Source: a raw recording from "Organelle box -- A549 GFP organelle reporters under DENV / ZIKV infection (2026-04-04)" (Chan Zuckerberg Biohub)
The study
Live A549 human lung adenocarcinoma cells, each well carrying one GFP-tagged organelle marker, were imaged in 3D on a spinning-disk confocal every 6 h, uninfected or infected with Dengue or Zika virus. For this marker there is one well per condition, with nine fields each.

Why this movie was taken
It is one field of the Zika well (D6), part of a systematic collection for comparing organelles across conditions; it was not chosen for what it shows. Left: GFP-tagged PEX3, a peroxisome marker, maximum projection (may not span the whole cell depth; gamma 0.7, brightest parts can saturate). Right: label-free phase of the same field, one plane. Five frames, at 0, 6, 12, 18 and 24 h after the first; filming began a few hours after virus was added (exact delay and dose not given). 0.352 µm per pixel. No channel reports which cells are infected. Cells can move, divide or detach unseen between frames. Bleaching, drift and focus are uncorrected. Fields of one well may overlap and are not independent replicates.

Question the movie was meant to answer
Do the amount, distribution or appearance of the PEX3-GFP signal, and the cells' shape and number, change over 24 h in the Zika well, and does any change differ from the uninfected and Dengue wells?

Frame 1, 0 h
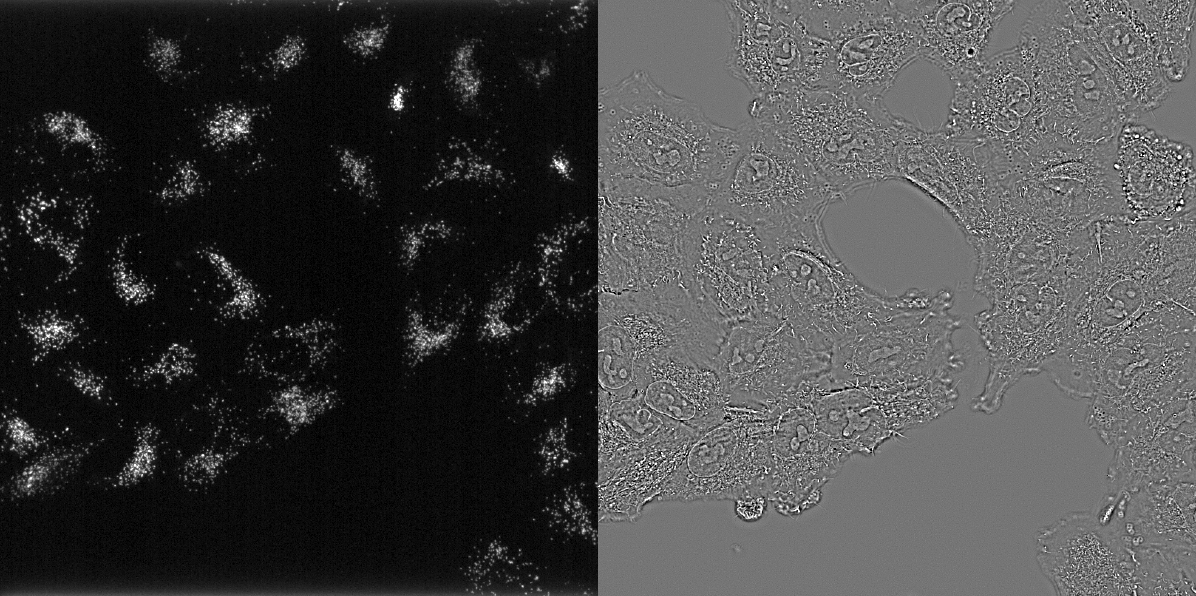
These A549 lung epithelial cells carry GFP on PEX3, a peroxisomal membrane protein that docks the chaperone PEX19 so that other membrane proteins can be inserted. Peroxisomes break down very-long-chain fatty acids, make ether lipids, handle hydrogen peroxide and host some of the antiviral adaptor MAVS. They move along microtubules and are maintained by growth, division and pexophagy. Zika replicates on remodelled ER membranes, and in other work flavivirus capsid has been linked to PEX19 disruption and peroxisome loss, so the experiment asks whether the organelle pool shrinks or relocates as infection proceeds.

At this first time point, a few hours after virus addition, the peroxisomes look abundant and discrete. Most cells hold many separate puncta gathered beside the nucleus as caps or crescents, probably around the microtubule-organizing centre, while a few spread them in a looser ring around a nucleus-sized void. Signal varies between cells, including two unusually compact, bright clusters; one lies in a coarsely granular cell that may be stressed. Phase shows mostly flat, adherent cells with clear nuclei and nucleoli, joined in a sheet with open gaps, and little rounding. No marker identifies infected cells, so this variety serves as the baseline, not evidence of infection.

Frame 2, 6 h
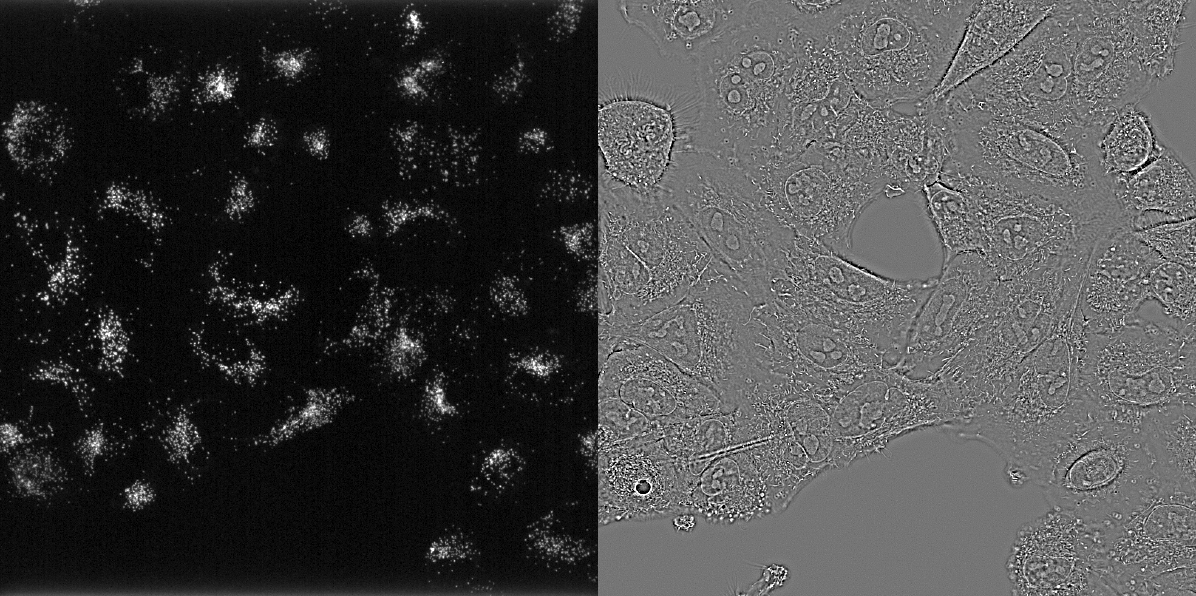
The A549 cells keep spreading, and their peroxisome pool persists without an obvious field-wide loss. Open ground falls from roughly a fifth of the field to about an eighth: the small upper gap has narrowed to a slit, the central gap has shrunk, and cells now bridge the channel that separated the two halves of the sheet, though the large lower gap remains. Migration and spreading probably account for this, with division possibly contributing.

PEX3-GFP still marks many separate puncta, mostly in perinuclear caps and arcs. Their changing shapes and positions fit organelles being carried along as cells move and repolarize, although 6 h gaps make many identities uncertain. One cell at the left edge has rounded up, bristling with retraction fibres, and its peroxisomes are dispersed around a darker centre. That suggests mitotic rounding, but no chromosomes or spindle are clear, and the puncta are not gathered in the two polar clusters described for dividing HEK293 and HeLa cells [PMC2633614], so stress-related detachment remains possible.

Other isolated changes, including a large vacuole-like body in one cell at lower left, cannot be assigned to Zika without an infection marker.

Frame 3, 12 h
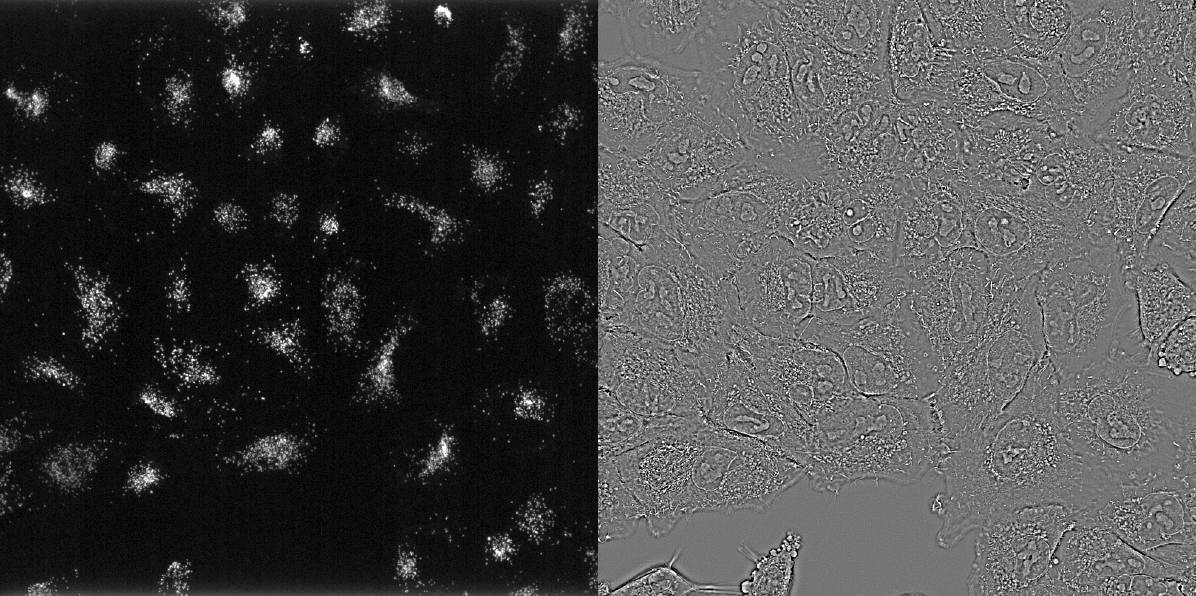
The A549 sheet has become nearly continuous while keeping its peroxisomes. Cells have closed the central gap and pushed broad, ruffled margins into the lower one, where two cells now sit at the bottom edge, one already studded with refractile blebs but still holding plentiful puncta. Spreading and migration explain the closure, probably with some division. The rounded cell at the left edge has given way to flat, adherent cells, which favours mitosis over detachment, though daughters cannot be traced across 6 h. At the right edge another cell has drawn in and thickened, its peroxisomes spread in a loose ring as in the earlier rounded cell, while its neighbour has rounded up and blebbed; again mitosis or stress could explain this.

PEX3-GFP still marks abundant separate puncta, but many long crescents have given way to compact patches beside nuclei. Crowding could gather the organelles around the microtubule-organizing centre, but an uninfected field whose sheet is about as full shows no such tightening, so crowding alone is a weak explanation. Infection-driven relocation is possible but unproven. Separate puncta argue against wholesale peroxisome loss or release of PEX3 into the cytosol.

At lower left, the vacuole-like body is no longer visible, while a similar dim, finely scattered peroxisome pool remains nearby, probably in the same cell. That body was therefore perhaps transient, or has left the phase plane.

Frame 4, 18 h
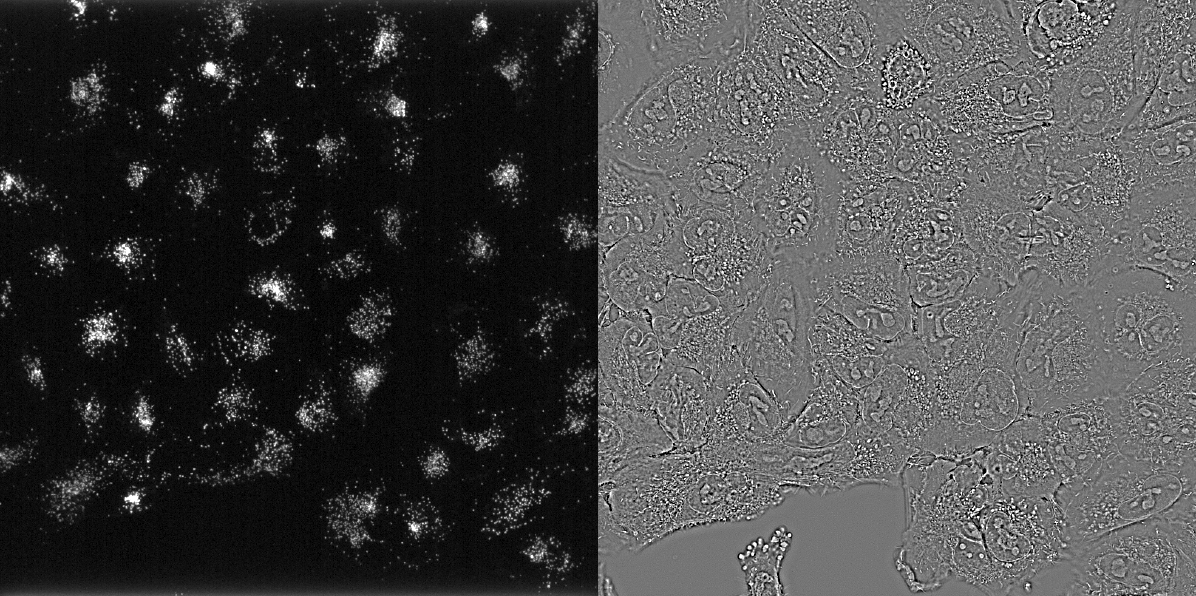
Signs of stress begin to spread through the A549 sheet, while its peroxisomes stay abundant and neighbours organize them differently. Cytoplasm that was finely textured at 12 h is now coarsely granular, with refractile vesicles, in many cells of the upper and central sheet, and small dark vacuoles open beside cells near the lower gap. Two uninfected fields stay smooth over the same interval, so ordinary crowding is an unlikely cause; infection is a candidate, but no marker shows which cells carry virus.

Cells on the right have pushed further into the lower gap. Several cells gather PEX3-GFP into dense patches, whereas one near the centre shows a sparse ring of puncta, probably around its nucleus. Along the gap margin, puncta form a string through a stretched region of the sheet, as expected if peroxisomes spread along microtubules in elongated cells. This variety argues against one uniform relocation or field-wide loss.

Two cells at the top stand out as rounded and vesicle-studded. The more granular one holds only scattered puncta, where a small compact cluster lay at 12 h; the other was already domed and keeps a compact pool. Neither shows a spindle, so stress fits better than mitosis. At the right edge, the drawn-in cell's place is taken by a flat cell with two abutting nuclei, consistent with a recent, perhaps incomplete, division.

The blebbed cell at the bottom edge still carries its beads, but its puncta are no longer visible in the part within the field. It may be retracting or dying, or its peroxisomes may lie outside the field.

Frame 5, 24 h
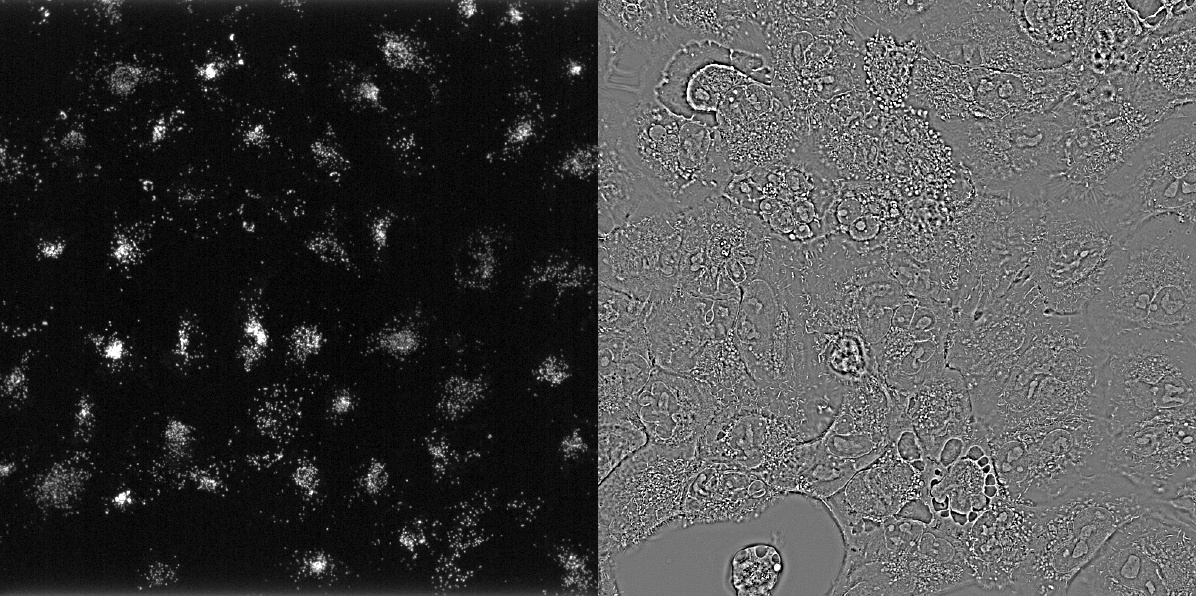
Cell stress is now widespread in the A549 sheet, yet most of the PEX3-GFP pool persists. Toward the top of the field, cells that had begun to granulate are packed with coarse granules and vesicles, one has drawn its margin into a thick fold, and a small vesicle-packed body, probably a dying cell or fragment, sits on the central sheet. Field-wide PEX3-GFP dips by about a tenth from its 18 h level, and by about a fifth in the granular zone. This could be local peroxisome loss, dispersal, bleaching, or cells lifting beyond the projected depth.

Small bright curls or rings, about 3 µm long, now stand apart from the main pools. They are too large for single ordinary peroxisomes, so they are probably clusters, enlarged organelles or membrane around a vesicle. Such isolated bright bodies become much commoner only now, also in a second Zika field, but remain rare in two uninfected and two Dengue fields. The granular cell near the top edge probably persists, making stress likelier than mitosis.

Near the lower gap, a cell wreathed in large vacuoles, where small ones had opened at 18 h, still overlies a compact peroxisome cluster, so vacuolation need not abolish the pool. Zika infection vacuolates other cells, probably through ER swelling [PMC7508361], and toxicity remains an alternative.

Neighbours have narrowed the gap, and the peroxisome string along its margin has resolved into separate clusters. A rounded, vesicle-filled cell occupies the gap, probably the formerly beaded one; dim puncta there weaken the idea that it had lost its peroxisomes.

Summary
A549 cells keep peroxisomes by importing membrane proteins through PEX3 and PEX19, balancing growth and division against pexophagy, and position them along microtubules. PEX3-GFP reports where that membrane lies, not whether the organelles work. At 0 h most cells hold many puncta in perinuclear caps or crescents. By 6 h cells have nearly closed the upper gap, and one rounded cell holds dispersed puncta; flat cells at that site by 12 h favour mitosis. By 12 h the central gap has closed and many pools have become compact patches, for which crowding alone is a weak explanation. At 18 h stress begins: coarse granules and vesicles appear in many cells, two rounded cells stand out near the top, and small vacuoles open near the lower gap, while puncta remain abundant. At 24 h granular, vesicle-filled cells are widespread toward the top, with small bright curls among sparser puncta, a vacuole-wreathed cell near the lower gap, and a rounded, vesicular cell inside it. Many neighbours still look flat and retain their peroxisomes.

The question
This movie answers partly, and two uninfected, two Dengue and one further Zika field help. Amount: total PEX3-GFP rises by about a quarter to 18 h as cells fill the field, then dips about 9%. Over that last interval the other Zika field dips about 5%, uninfected fields change by −2% and +10%, and Dengue fields by −5% and +5%, so no clear Zika-specific loss is seen. In other work Zika lowered PEX proteins at 24 h in fetal astrocytes, with much stronger loss by 48 h [PMC6678468], so this window may be early. Distribution: pools tighten by 12–18 h in both Zika fields and, less clearly, in Dengue, but not in uninfected fields, even one equally full; the ranges overlap. Appearance: isolated bright bodies, curls included, number 16 and 19 in the Zika fields at 24 h, against 0 and 3 uninfected and 5 and 4 Dengue. Cells: coarse granularity covers about 28% of this field and 27% of the other Zika field at 24 h, against 2–5% uninfected and about 18% in Dengue. Cells seem more numerous, but division and migration cannot be separated. Infected cells are unmarked, each condition is one well, and bleaching and focus are uncorrected, so these differences fit infection without proving it.

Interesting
1. Bright PEX3-GFP curls or rings, about 3 µm long, appear among granular cells at 24 h, and isolated bright bodies of this kind are commonest in the Zika fields. They could be clustered or enlarged peroxisomes, membrane around vesicles, PEX3 on mitochondria, or autofluorescence in dying cells. The association is fairly clear, its meaning uncertain. Test with PMP70, catalase, mitochondrial and LAMP1 markers, plus untagged cells.

2. A heavily vacuolated cell overlies a compact peroxisome cluster at 24 h. Vacuolation and peroxisome loss may be separable, though overlap with a neighbour is possible. Moderate confidence. Capsid can lower peroxisome number in A549 cells even when it cannot bind PEX19 [PMC8874546], so the route to loss is itself unsettled. Test with NS3 or double-stranded RNA staining, an ER marker and 3D stacks.

3. Peroxisome patches tighten by 12 h, but not in uninfected sheets that fill in the same way. Infection could gather organelles near the centrosome, or the wells could differ in some other respect. Moderate confidence in the trend, low in the cause. Test by measuring peroxisome-to-centrosome distance against local density in infected and uninfected cells, with nocodazole to test microtubule dependence.

